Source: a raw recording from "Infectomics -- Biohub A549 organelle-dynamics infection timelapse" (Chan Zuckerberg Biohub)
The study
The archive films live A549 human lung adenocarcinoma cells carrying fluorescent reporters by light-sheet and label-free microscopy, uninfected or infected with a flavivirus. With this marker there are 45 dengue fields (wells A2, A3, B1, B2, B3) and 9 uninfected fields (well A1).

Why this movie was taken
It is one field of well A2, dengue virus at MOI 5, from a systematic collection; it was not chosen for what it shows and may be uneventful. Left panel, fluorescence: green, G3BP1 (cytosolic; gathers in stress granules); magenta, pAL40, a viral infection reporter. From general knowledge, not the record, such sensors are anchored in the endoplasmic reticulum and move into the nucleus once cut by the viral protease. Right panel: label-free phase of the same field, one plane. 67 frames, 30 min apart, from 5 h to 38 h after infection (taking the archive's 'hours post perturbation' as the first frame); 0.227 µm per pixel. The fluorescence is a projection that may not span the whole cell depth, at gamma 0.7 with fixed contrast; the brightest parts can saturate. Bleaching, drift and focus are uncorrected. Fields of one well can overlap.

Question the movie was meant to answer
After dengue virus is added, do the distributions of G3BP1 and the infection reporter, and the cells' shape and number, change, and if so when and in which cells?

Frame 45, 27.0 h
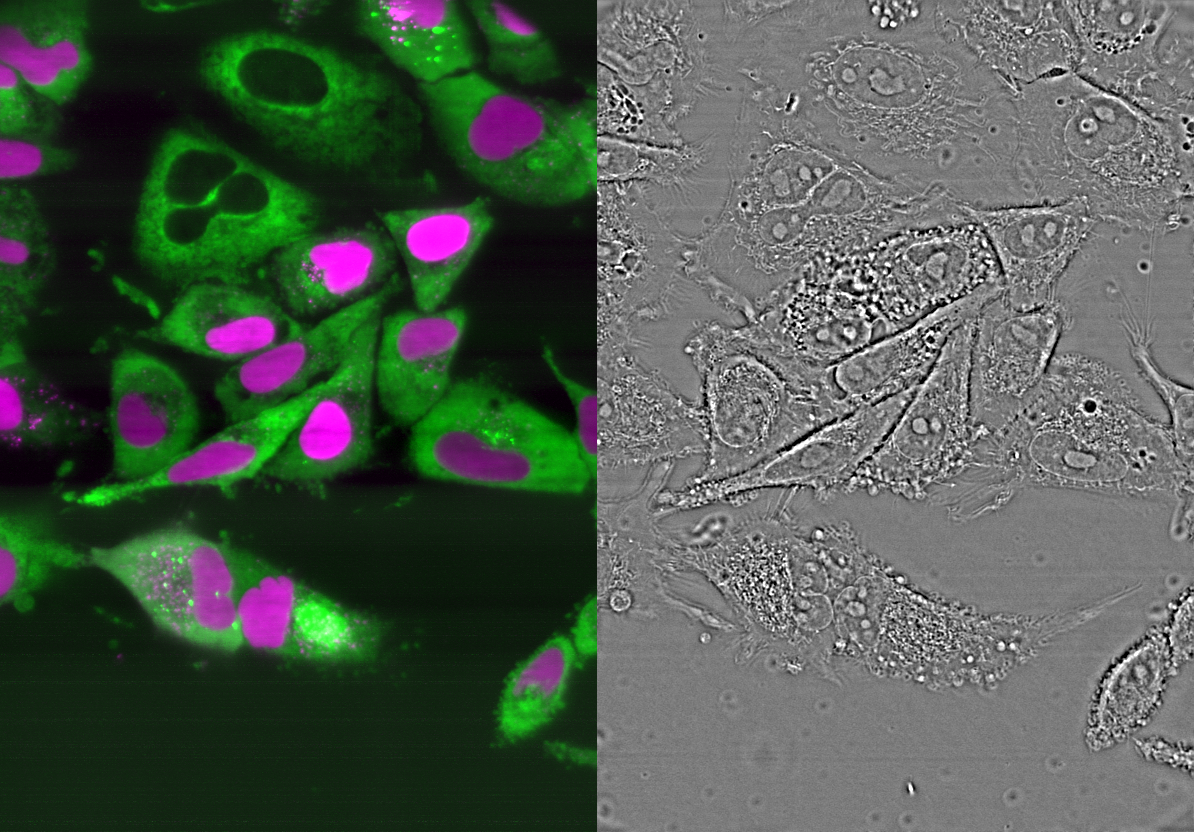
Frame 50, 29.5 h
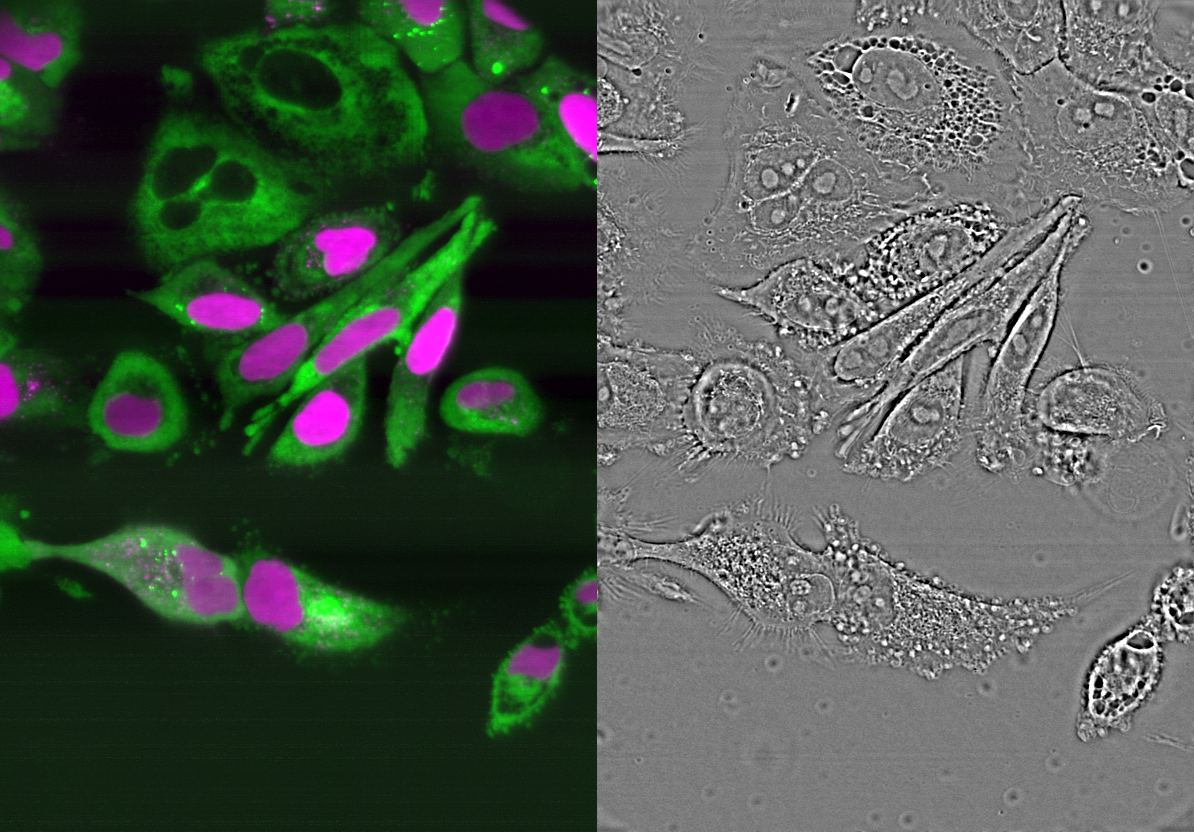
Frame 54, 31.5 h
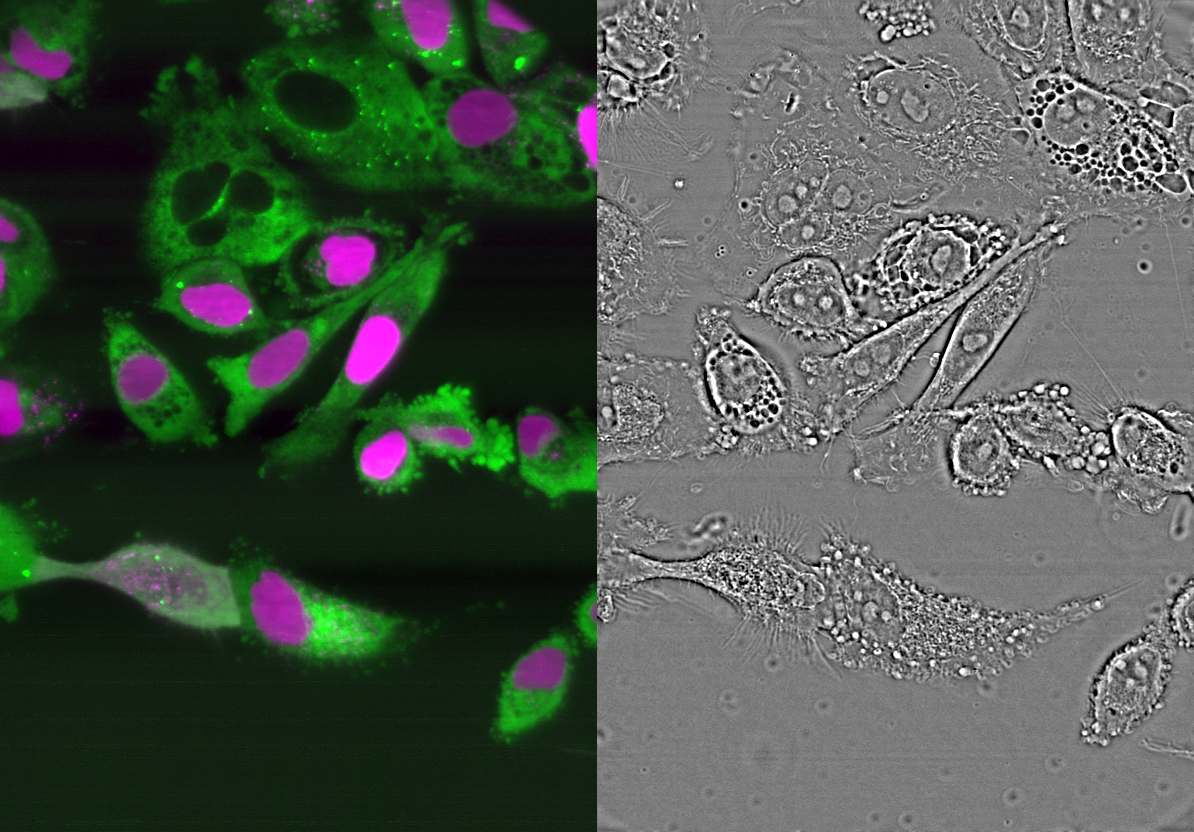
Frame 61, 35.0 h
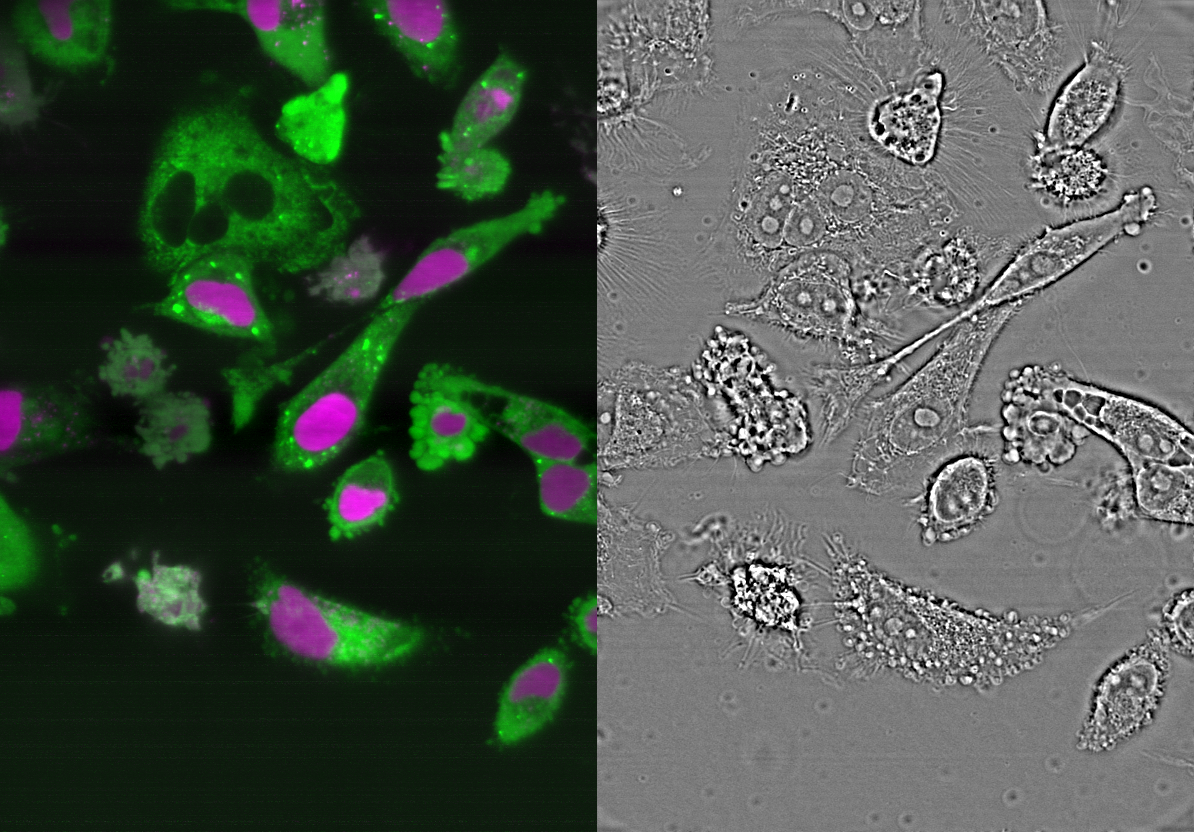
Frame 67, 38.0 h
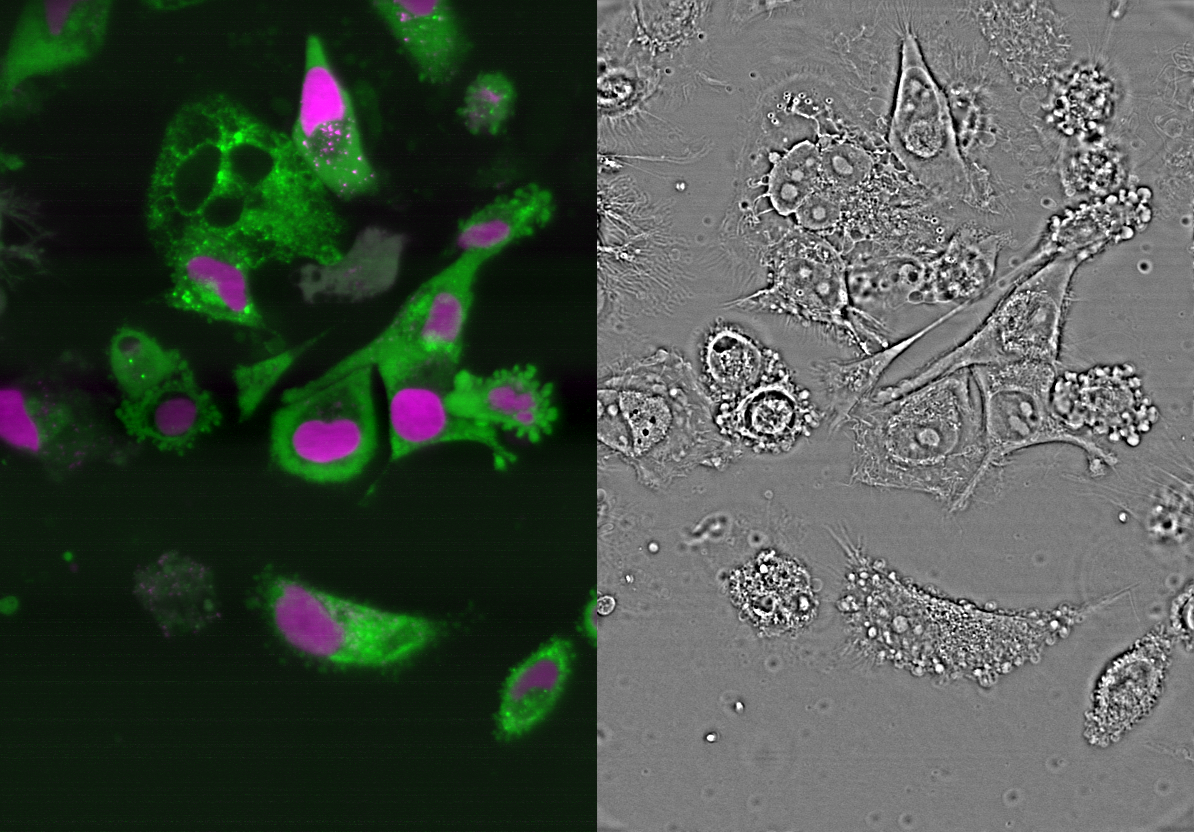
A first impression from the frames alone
Large vacuoles appear and resolve in several cells within a few hours, with G3BP1 foci emerging as they collapse in one cell. Frames: from about 29 to 33 h several separate cells fill with round G3BP1-free vacuoles that are clear in phase. In the upper cell they nearly vanish between 30.5 and 31.5 h just as many small G3BP1 foci appear. Other cells clear at other times, and some then die. Established knowledge: related flaviviruses can cause ER-derived vacuolation resembling paraptosis. Inference: vacuoles that shrink this fast suggest an osmotic or ion-driven swelling that can be reversed, and the recovery phase, or the water and crowding change it brings, could trigger condensation. The upper cell has too little sensor to show whether it is infected, so a field-wide stress or secreted signal is also possible.

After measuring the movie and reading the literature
Some vacuole-filled cells clear in dengue-treated wells
In wells given dengue virus, single lung cells filled with clear bubbles about a day later, and four of the seven such cells followed lost them again within hours, while two uninfected fields showed none; that this clearing causes G3BP1 granules was not shown.

The mechanism could not be tested: there is no organelle marker, osmotic test or infection readout for the upper cell, and not all fields were scored. What can be judged is whether vacuoles appear and clear, and whether foci follow.

Zika virus is known to produce large vacuoles in infected cells, described as ER-derived and leading to death. In this dengue field round vacuoles appear at the same places in single-plane phase and as G3BP1 holes, so projection alone cannot have made them. The upper cell goes from 2 to 52 counted vacuoles between 28 and 30 h, and from 40 to 3 in the half hour ending at 31.5 h; 12 to 16 return at 33 to 34 h. Its neighbour peaks at 43 and falls to 9, 1 to 1.5 h behind.

Of seven vacuolated cells followed across four dengue fields, four cleared, one died filled, one entered an apparent division filled, and one was still filled at the end. They were picked by eye. In A3 a cell filled, cleared between frames 43 and 45 and was alive 3 h later. In B1 a filled cell rounded with dispersed sensor, and the cells in its place lacked large vacuoles; division is inferred. Lasting survival was not shown for any of them.

Two control fields, both from one well, showed no such cells at sampled frames. Their densest window held at most 19 vacuole-like discs, against 30 to 38 late in dengue fields, though dengue fields reached 27 earlier from other structures. An unexplained jump between images at frames 41-43 coincides with the first vacuolated cells in this field, so a disturbance keeps some weight; onsets at frame 39 in A3, 49 in the upper cell and 64 in B2 speak against one common event.

The G3BP1 link is weak. In the upper cell puncta appear at 31.0 h and sharpen as vacuoles vanish. With 30 min sampling the order is barely resolved, and vacuole walls in a projection could hide or mimic early puncta. The neighbour has almost no foci just after clearing, though spots rise again later; the A3 cell shows a few larger foci only 1.5 to 3 h after clearing; the tri-nucleate cell gains foci with only small holes. One clear coincidence does not show cause.

Best reading: swelling of an unidentified internal compartment, associated with dengue treatment and sometimes reversible, beside a separate late rise in G3BP1 foci. Against the nearest opened paper, what is left as new is the clearing within hours, in four cells.

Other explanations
1. Macropinosome or endolysosome swelling instead of ER, about 40%. For: clear vacuoles of mixed size that vanish quickly. Against: nothing decisive; no markers.
2. Field-wide disturbance, about 10%. For: image difference jumps at frames 41-43 in A2, near the first onsets in A2 and B1; upper cell has no measurable sensor. Against: A3 begins earlier (39), the upper cell at 49 and the B2 cell at 64; controls clean at sampled frames.
3. Secreted signal acting on uninfected bystanders, about 10%. For: sensor-poor upper cell. Against: six of seven followed cells have nuclear sensor; the upper cell may simply lack the reporter.
4. Well effect or phototoxicity that depends on infection, about 10%. All controls come from one well.
5. Focus or projection artefact, under 3% for the vacuoles: single-plane phase and projected fluorescence agree, and nucleoli stay sharp when vacuoles vanish.
6. Foci are ordinary late G3BP1 bodies independent of clearing, about 75%. For: right neighbour has almost none just after clearing; tri-nucleate cell gains them with little vacuolation. Against: exact timing in the upper cell; the small holes in the tri-nucleate cell and later foci in A3 leave a delayed or minor link possible.

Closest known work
NEAREST OPENED: PMC9555206 (passages). Zika in human neural progenitors, 217 of 247 infected cells (88%) vacuole-positive; cites an earlier report, not opened, of massive vacuolisation and paraptosis-like death in Zika-infected HeLa cells, fibroblasts and astrocytes. Same: flavivirus and large cytoplasmic vacuoles. Differs: Zika, other cells, no reversal or G3BP1 in the passages read. Left as new: clearing within hours in single cells of dengue-treated A549 wells.
PMC8121593 (opened, passages): dengue in whole blood, vacuolated cells 82.5% against 24% in mock at 24 h, linked to TNF-alpha. Same: dengue and vacuoles. Differs: blood monocytes, fixed stain, no tracking.
PMC11581322 (not opened; abstract opening): transient vacuolisation by BK polyomavirus at very high dose, from 3 h. Transient virus-linked vacuoles are thus known in another virus.
PMC7508361 (not opened): Zika in myoblasts, caspase-independent effect.
PMC5225315 (not opened): dengue and Zika repress translation but uncouple it from stress responses.
PMC7948973, PMC7921423 (not opened): crowding drives condensates; plausibility only.

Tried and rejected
A filled-hole detector missed most packed vacuoles. A ring-based detector marked thin, unvacuolated cytoplasm, and its table did not print. Whole-field disc counts rose in dengue (A2 182 to 431, B1 323 to 699, A3 220 to 457, B2 120 to 539) and fell in controls (217 to 102, 275 to 195), but cell edges, blebs and dead cells score. Whole-field spot counts do not separate dengue from control (late values 243-474 against 248-349). Spot counts in vacuolated cells include walls between vacuoles. Median G3BP1 in the upper cell rose about 58% (0.118 at frame 51 to 0.187 at 54), but loss of holes, thickness and focus are mixed, so it is not read as crowding. The nucleus finder failed in most frames of a check. The ellipses are fixed, so values after about frame 58 mix cells. The BK polyomavirus paper could not be opened, as calls ran out.

